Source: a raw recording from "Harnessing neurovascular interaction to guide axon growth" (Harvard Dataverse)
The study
The authors grow microvessels from human brain endothelial cells (hCMEC/D3, unlabelled) and GFP-labelled human brain pericytes in a collagen/hyaluronan gel inside a microfluidic device, for use as a spinal cord injury scaffold. No neurons or axons are described in this assay.

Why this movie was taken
It is one of many fields recorded to measure vessel barrier function, with or without thrombin, a barrier-disrupting control. This gel was, from its file name, grown without flow; no thrombin is named. The paper gives day 5. 4-kDa FITC-dextran is perfused through the gel, outside the vessels; pump rate and perfusion onset are unrecorded. One confocal plane, one grey channel (488 nm): GFP and dextran are both bright and cannot be separated by colour; regions lacking both look dark. 59 frames, 61.1 s apart, 0 to 59.0 min; 0.82 µm/pixel, field about 630 µm wide. Smoothed and shrunk; one fixed contrast, gamma 0.7. Not registered, so drift can move cells or take them out of the plane. The view changes abruptly at frame 28, inferred to be a sample or focus shift; horizontal seams are also artefacts. The field need not contain a lumen.

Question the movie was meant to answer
How does fluorescence change over time in the gel and inside any vessel lumen in this plane?

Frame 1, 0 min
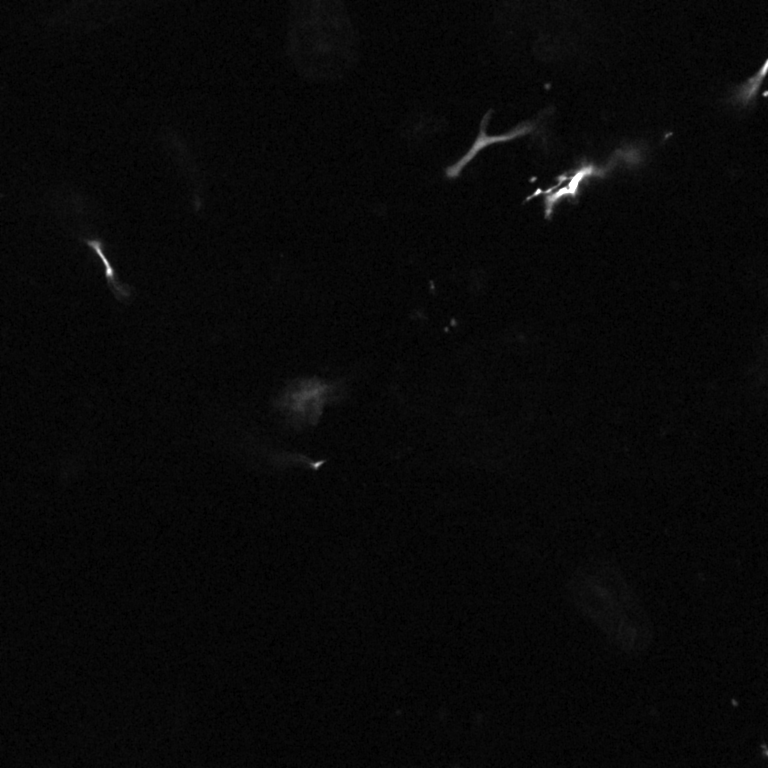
The gel is a three-dimensional co-culture in which human brain endothelial cells assemble into microvessels and brain pericytes settle among or along them. In brain capillaries, tight junctions restrict passage between endothelial cells, and pericytes support that barrier through contact and secreted signals. The assay tests it from the outside in. Small 4-kDa dextran should spread through the hydrated matrix by flow and diffusion, and a sealed lumen should stay darker than the gel, while a leaky one should fill. This gel was grown without flow, which in other endothelia often leaves junctions less mature.

At this moment the matrix is still nearly black, so little dextran has reached this plane, and the bright signal is most likely GFP in pericytes. One extends a slender, forked process, another has a ragged, branched edge with small bright fragments beside it, and a third is a short spindle, shapes that suggest cells gripping and probing the matrix. Their processes fade where they leave the optical plane, and the hazy patches are probably cells above or below it. The endothelium is unlabelled, and with no tracer around it to outline a lumen, neither a vessel nor its barrier can be judged yet. Pericyte position alone does not prove a vessel is there.

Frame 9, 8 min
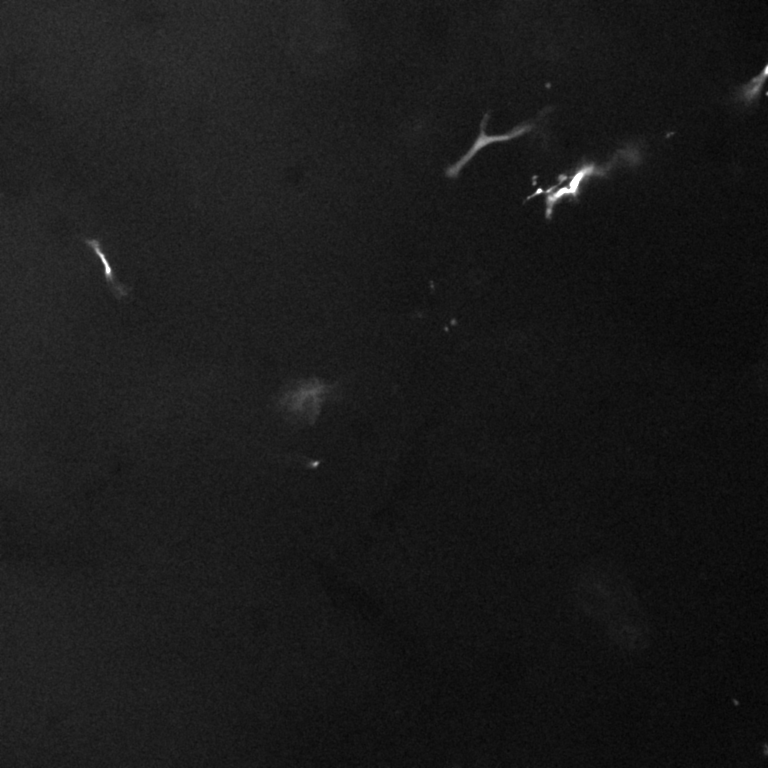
The tracer is now entering the gel, and the interstitial space around the cells is filling. The matrix brightens first around the lone short pericyte, from about 2-3 min, and the signal then extends toward the forked and ragged pericytes. It leaves a steep gradient: at 8 min the near side is about two and a half times brighter than the far side, so the source lies beyond the lone pericyte. A 4-kDa dextran diffuses only slightly more slowly in collagen than in solution, where it was measured at about 135 µm²/s [PMC3842966]. Diffusion alone could therefore carry it a few hundred micrometres in 8 minutes, so any contribution from flow cannot be separated here.

As the matrix brightens, a faint oblique dark streak emerges in the gel well below the pericytes, with a second, barely visible one angling from its end and a small dark spot nearer the forked cell. These could be unlabelled endothelial cells or a lumen excluding dextran, but all are too faint to call a vessel, and barrier function remains untested.

The main pericytes keep their shapes, so they show no contraction or retraction. The faintest out-of-plane cells are probably being masked by the tracer, while the small bright tip's lost tail could also reflect slight focus drift.

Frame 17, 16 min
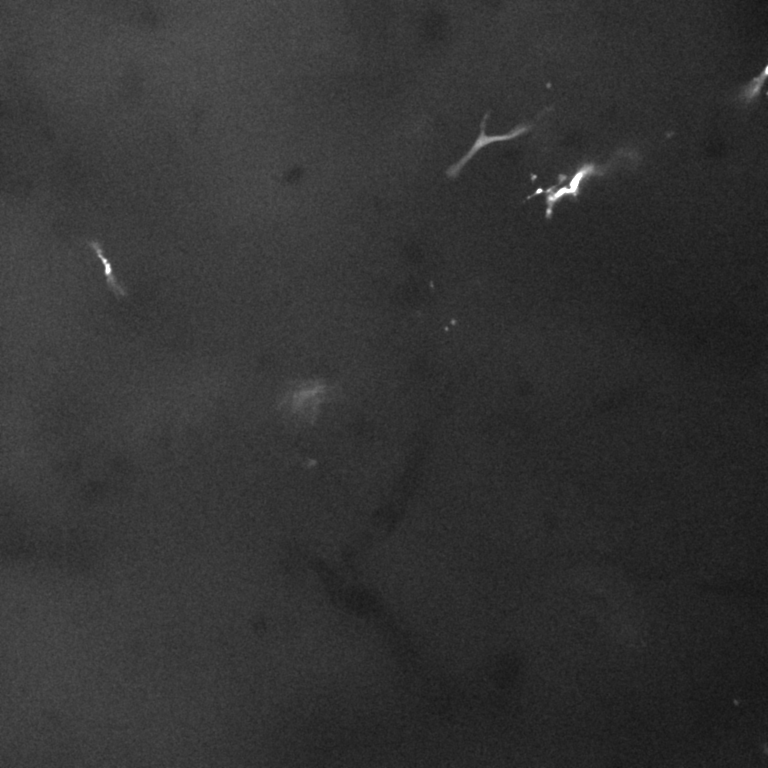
The interstitial space keeps loading with dextran, and that rising tracer is now outlining what excludes it. The matrix brightens almost threefold in 8 minutes, still highest on the side of the lone short pericyte, so supply continues from there and the gel has not equilibrated.

The oblique streak stands out against the gel, and its second arm, angling back toward the central cells, becomes plain from about 9-11 min, making a V. The arms are each roughly 100 µm long or more and up to 20-30 µm wide, which would fit a branching endothelial vessel. A solid cord of cells would also look dark, because intact membranes keep dextran out, so a lumen is not proven. The oblique arm stays about a quarter dimmer than the gel beside it throughout. Its light therefore rises in step with the gel, probably as blur from above and below, with no sign of filling. Scattered dark spots are probably single unlabelled cells or cross-cut strands.

The lone short pericyte is restless. From about 9 min its smooth shaft becomes beaded, and the swellings change place from one minute to the next while the ragged cell's sharp processes hold still. Focus drift alone would not shuffle them, so local movement is likely, probably membrane blebs or cargo passing along a thin process. No cell body moves or contracts.

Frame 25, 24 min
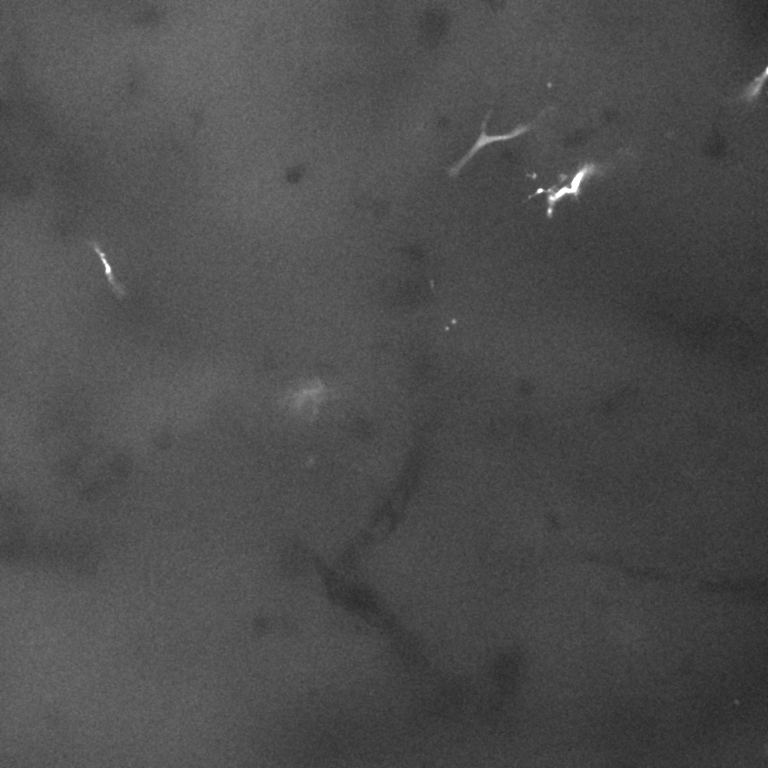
Dextran keeps accumulating in the interstitial space, and the far side of the gel is now clearly loading too. The matrix gains about 80% over these 8 minutes, without a plateau. It remains roughly one and a half times brighter on the lone short pericyte's side, so the gel has not equilibrated.

The unlabelled cells stand out better against this tracer. Both arms of the V remain darker than the gel by a constant fraction, and a thinner strand, roughly 150 µm long, becomes clearer from about 17 min on the far side. Since it emerges as the surrounding dextran rises, it was probably there already rather than newly grown.

The arm toward the central cells now shows structure. Near the corner of the V, from about 20 min, a small paler space lies between dark edges some 16 µm apart and is nearly as bright as the gel. That could be tracer inside a lumen, or gel between neighbouring endothelial cells, and one plane cannot decide. Its brightness relative to the gel hardly changes, so filling is not caught in progress. The other arm shows no such space, but a solid cord would look the same, so the barrier remains unproven.

The lone pericyte's beads keep shifting along its shaft, while the other main pericytes hold their shape. The ragged cell's hazy extension fades, probably through masking or slight focus drift.

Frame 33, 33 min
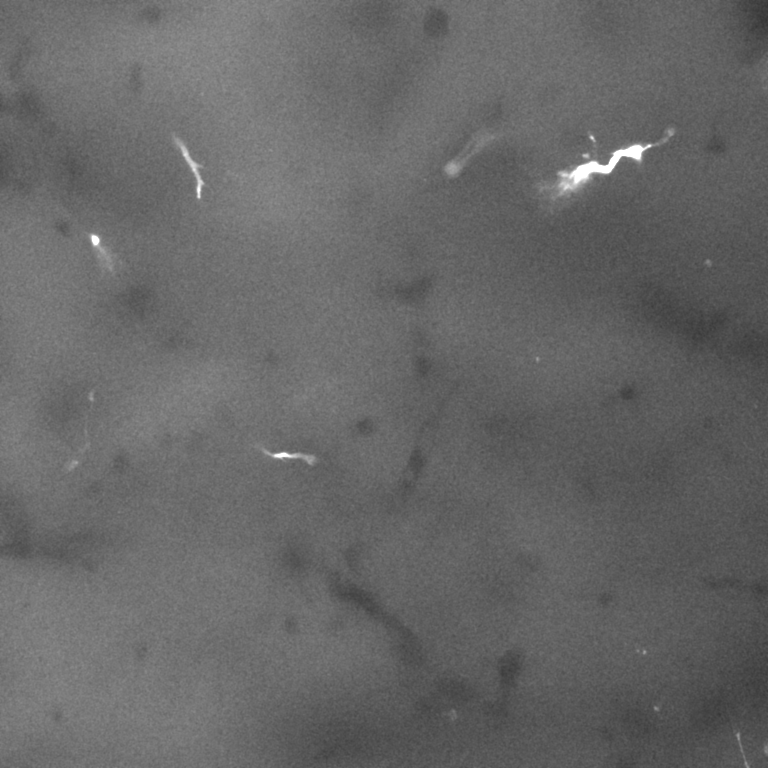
The gel is still loading with dextran, but the apparent remodelling of the pericytes is not biological. Within one minute, between about 26.5 and 27.5 min, every cell changes at once, with new pericytes appearing and others vanishing, so a different depth is now being sampled. The ragged pericyte proves to have a winding body roughly 120 µm long with beaded processes, while the forked cell blurs to a hazy rod; neither can have grown or retracted so abruptly. Fine processes that sharpen afterward probably reflect continuing focus drift.

From 27 to 33 min the matrix brightens by about a fifth at an undiminished pace, and the far side remains somewhat dimmer. Brightness across the jump is not strictly comparable.

The oblique arm of the V stays darker than this brighter gel, so it spans some depth, though its contrast begins to ease by 33 min. In the other arm the new depth shows a dark knot, and above it a pale oval space bounded by thin dark edges, roughly 12 µm across and 25 µm long. This is the best candidate so far for a small lumen, and if so, it already holds dextran. Gel enclosed between two endothelial cells would look the same. No pericyte lies along either arm here, so the barrier is still unproven.

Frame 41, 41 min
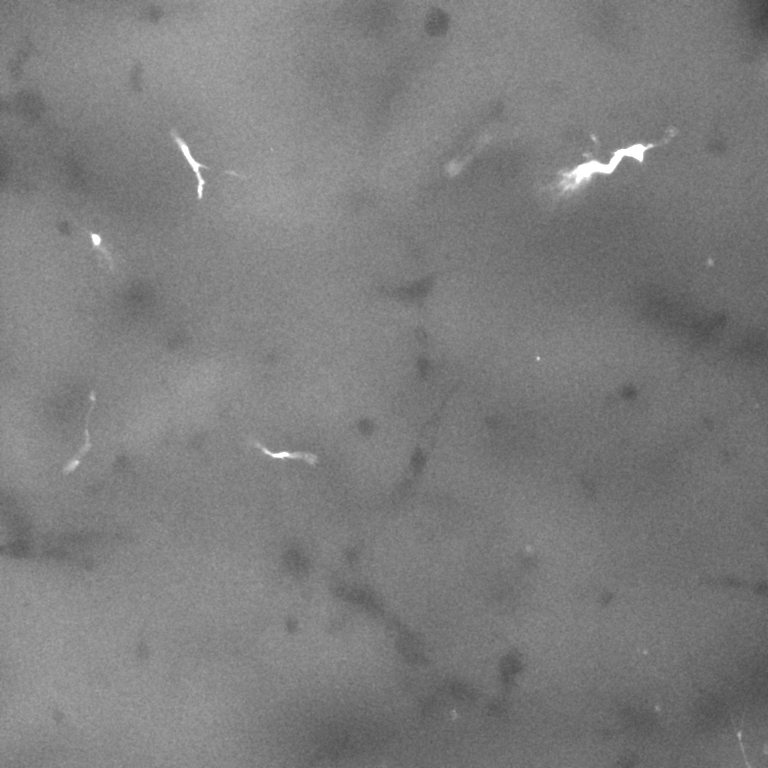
The gel takes up dextran as fast as at any time so far, so the interstitial space is far from equilibrated. The matrix gains about a third over these 8 minutes. The far side now gains slightly faster than the near side, so the gradient is flattening while supply continues by diffusion, with or without flow.

The oblique arm of the V stays darker than the gel, but its contrast falls from about 20% to 15% and it breaks into dark pieces separated by paler stretches. Dextran could be entering a lumen there, but the pericytes argue for caution. As the hazy rod fades, the short branched pericyte and a thin, kinked cell brighten, and a sliver of process appears beside the branched cell from about 34-36 min. Opposite changes in different cells fit slow focus drift better than coordinated growth or retraction. Some round dark cells likewise sharpen while another fades. The arm is therefore probably being cut at a slightly different depth, through endothelial cells and the gel between them.

The pale oval space in the other arm persists, only a few per cent dimmer than the gel, with dark edges on both sides. Its brightness follows the gel's, so this interval does not catch it filling. It remains a possible dextran-containing lumen, and neither leak nor an intact barrier is shown.

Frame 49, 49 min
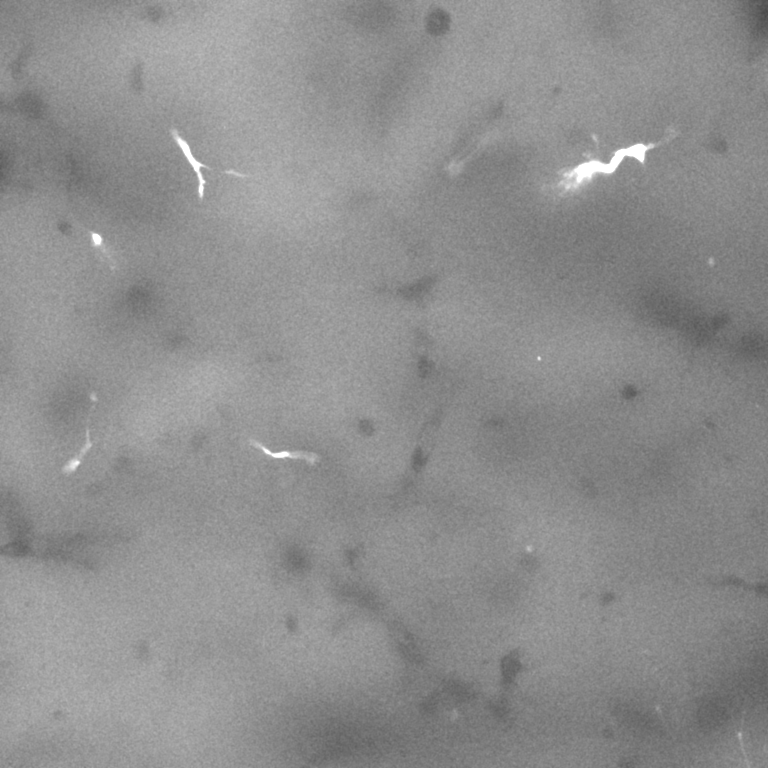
The interstitial space is still taking up dextran at close to its earlier pace: the matrix gains about a fifth over these 8 minutes, and the far side stays a little dimmer. Uptake is easing slightly, as expected when the difference between supply and gel shrinks, but there is no plateau.

The oblique arm of the V loses a little more contrast, its dark pieces becoming paler and softer, while several round unlabelled cells stay dark and sharp. Tracer entering a lumen could produce this. However, the branched pericyte's sliver and the kinked cell's body keep brightening as the hazy rod fades, so slow focus drift, with the arm leaving the plane, remains the likelier cause. Leak is not shown.

The pale oval space in the other arm keeps its dark edges and its brightness relative to the gel. A sealed lumen would fall behind as the gel loads, so this space is either open to dextran or not a lumen.

The hazy rod-like pericyte has faded to a pale line beside a slender dark streak. It may lie along an unlabelled endothelial strand, as pericytes do on capillaries, but one plane cannot establish contact. The brightest pericytes hold their shape, giving no sign of contraction.

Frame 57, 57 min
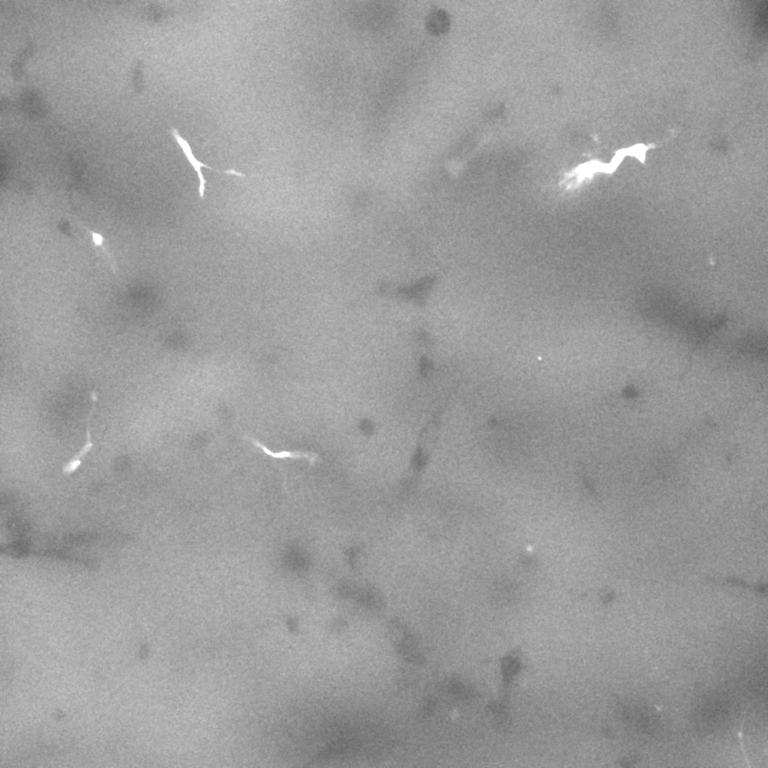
The gel is still loading with dextran. The matrix gains another eighth or so over these 8 minutes, at about two thirds of its fastest rate, so supply is slowing but balance has not been reached. The far side gains faster than the near side and is now only slightly dimmer, so the gradient across the field has largely flattened.

The branched pericyte looks more connected, probably because the plane is still drifting. The sliver beside it is now joined to it by a thin bridge, so it is most likely that cell's own branch. The small bright pericyte shows a faint second process opposite its tail, suggesting a bipolar cell, but it is clearer in some frames than others. Neither body moves or contracts, and slow outgrowth cannot be fully excluded.

The V's oblique arm remains pale, broken pieces. Its other arm still holds the pale oval space between dark edges, about 5% dimmer than the gel and rising with it. The faded rod is also a pale core between darker margins, which could be residual GFP beside endothelium. If the oval space is a lumen, it was open to dextran before it could be seen clearly; gel between cells remains possible, so no permeability can be measured.

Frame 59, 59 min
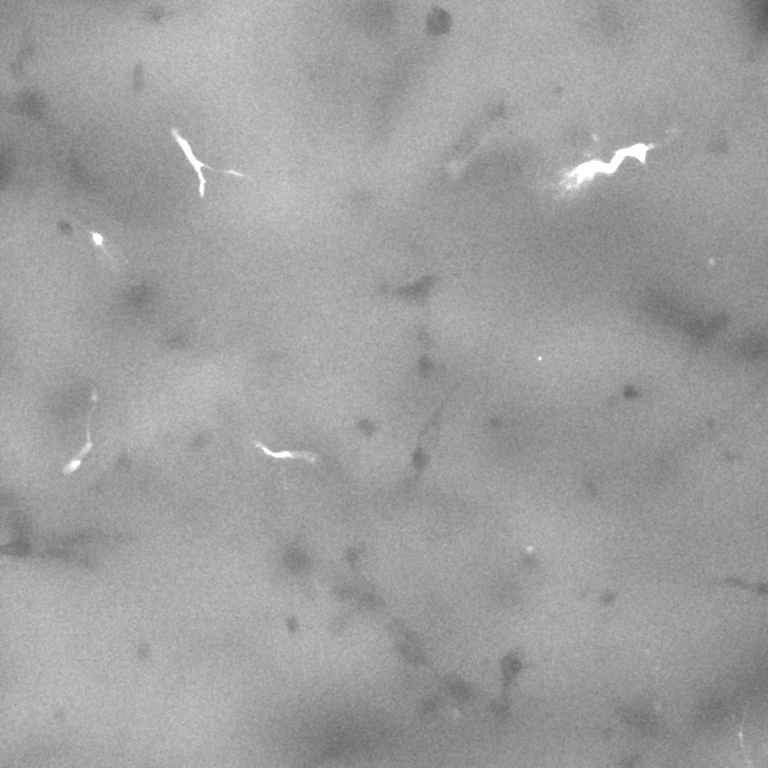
The gel's dextran continues to rise over these two minutes, by about 3%, the same pace as in the preceding minutes. Supply therefore still exceeds spread, no plateau is reached, and the far side is still slightly dimmer.

The small pericyte's faint tail goes from one strand to two splayed ones, while the kinked cell and the branched cell's side branch do not change. Both cell bodies stay in place. Because neighbouring fine processes hold still, focus drift alone explains the tail poorly; local movement within it is at least as likely, though it is close to the noise.

The V's oblique arm remains a faint chain of dark pieces, its contrast about half of what it was soon after the change of depth. The pale oval space between dark edges in the other arm persists without brightening relative to the gel.

Over the hour, dextran loaded the interstitial space while unlabelled cells excluded it. One small space looks enclosed by dark edges and about as bright as the gel, a possible lumen open to the tracer. One plane without endothelial staining cannot prove it, so the field shows neither a leaky nor an intact endothelial barrier.

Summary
Human brain endothelial cells and pericytes share a collagen/hyaluronan gel, and dextran supplied outside the vessels should reveal whether any lumen stays sealed. At 0 min the matrix is nearly black and mainly GFP-labelled pericytes show. From about 2-3 min, dextran enters from the lone short pericyte's side, leaving a steep gradient that flattens over the hour. By 16 min it surrounds unlabelled structures that exclude it: scattered round cells and a V of two strands, probably endothelial. They become visible because the tracer rises, not because they grew.

Around 27 min the whole view changes to another depth, so the pericytes' sudden new shapes are not remodelling. Loading continues at full pace until about 45 min, then slows to about two thirds of its peak, and is still rising at 59 min. No pericyte body contracts or migrates, but from about 9 min the lone pericyte's shaft becomes beaded and its swellings shift within minutes, which looks like real local movement. Slower changes in other processes, and the fading of the V's oblique arm, fit continuing focus drift better.

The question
Partly answered. Gel fluorescence rises from near black at 0 min to about a fifth of its final level at 16 min, about half at 33 min and about 85% at 49 min, with no plateau by 59 min. Diffusion and flow cannot be separated, and brightness across the depth change is not strictly comparable.

The lumen half is not answered. The V's oblique arm stays about a quarter dimmer than the gel from 8 to 27 min, so it shows no filling then. Its contrast falls to about 11% by 59 min; leakage could do this, but so could leaving the plane, and a solid cord would also look dark. The V's other arm contains a small pale space between dark edges that follows the gel within about 5%. It is either a lumen already open to dextran or gel between cells. No permeability or intact barrier can be claimed.

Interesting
1. The strand of the V running toward the central cells encloses a pale oval space, roughly 12 by 25 µm, from about 28-33 min to the end; a similar one appears near the V's corner at about 20 min, before the depth change. Its steady ratio to the gel means any filling happened earlier. Low confidence that it is a lumen. Endothelial membrane and junction staining with z-stacks, plus a second-colour tracer perfused inside the vessels, would decide.

2. The lone pericyte's shaft beads from about 9 min while its neighbours' sharp processes stay still. Blebbing, moving cargo or light stress are possible. Moderate confidence in movement, low for cause. Faster z-stacks with membrane and actin markers, at several light doses, would test this.

3. Pericytes appear unevenly associated with strands: none lies clearly along the V, while the faded rod-like cell lies beside a dark streak. Moderate confidence for this plane, low for the gel. Three-dimensional imaging with endothelial and basement membrane markers could measure coverage.

4. Several round, unlabelled bodies stay dark from 33 to 59 min despite surrounding dextran. They may be single endothelial cells, or GFP-negative pericytes, with intact membranes. Moderate confidence that they exclude tracer, low for identity; cross-cut strands are possible. Nuclear, viability and cell-type staining would test this.

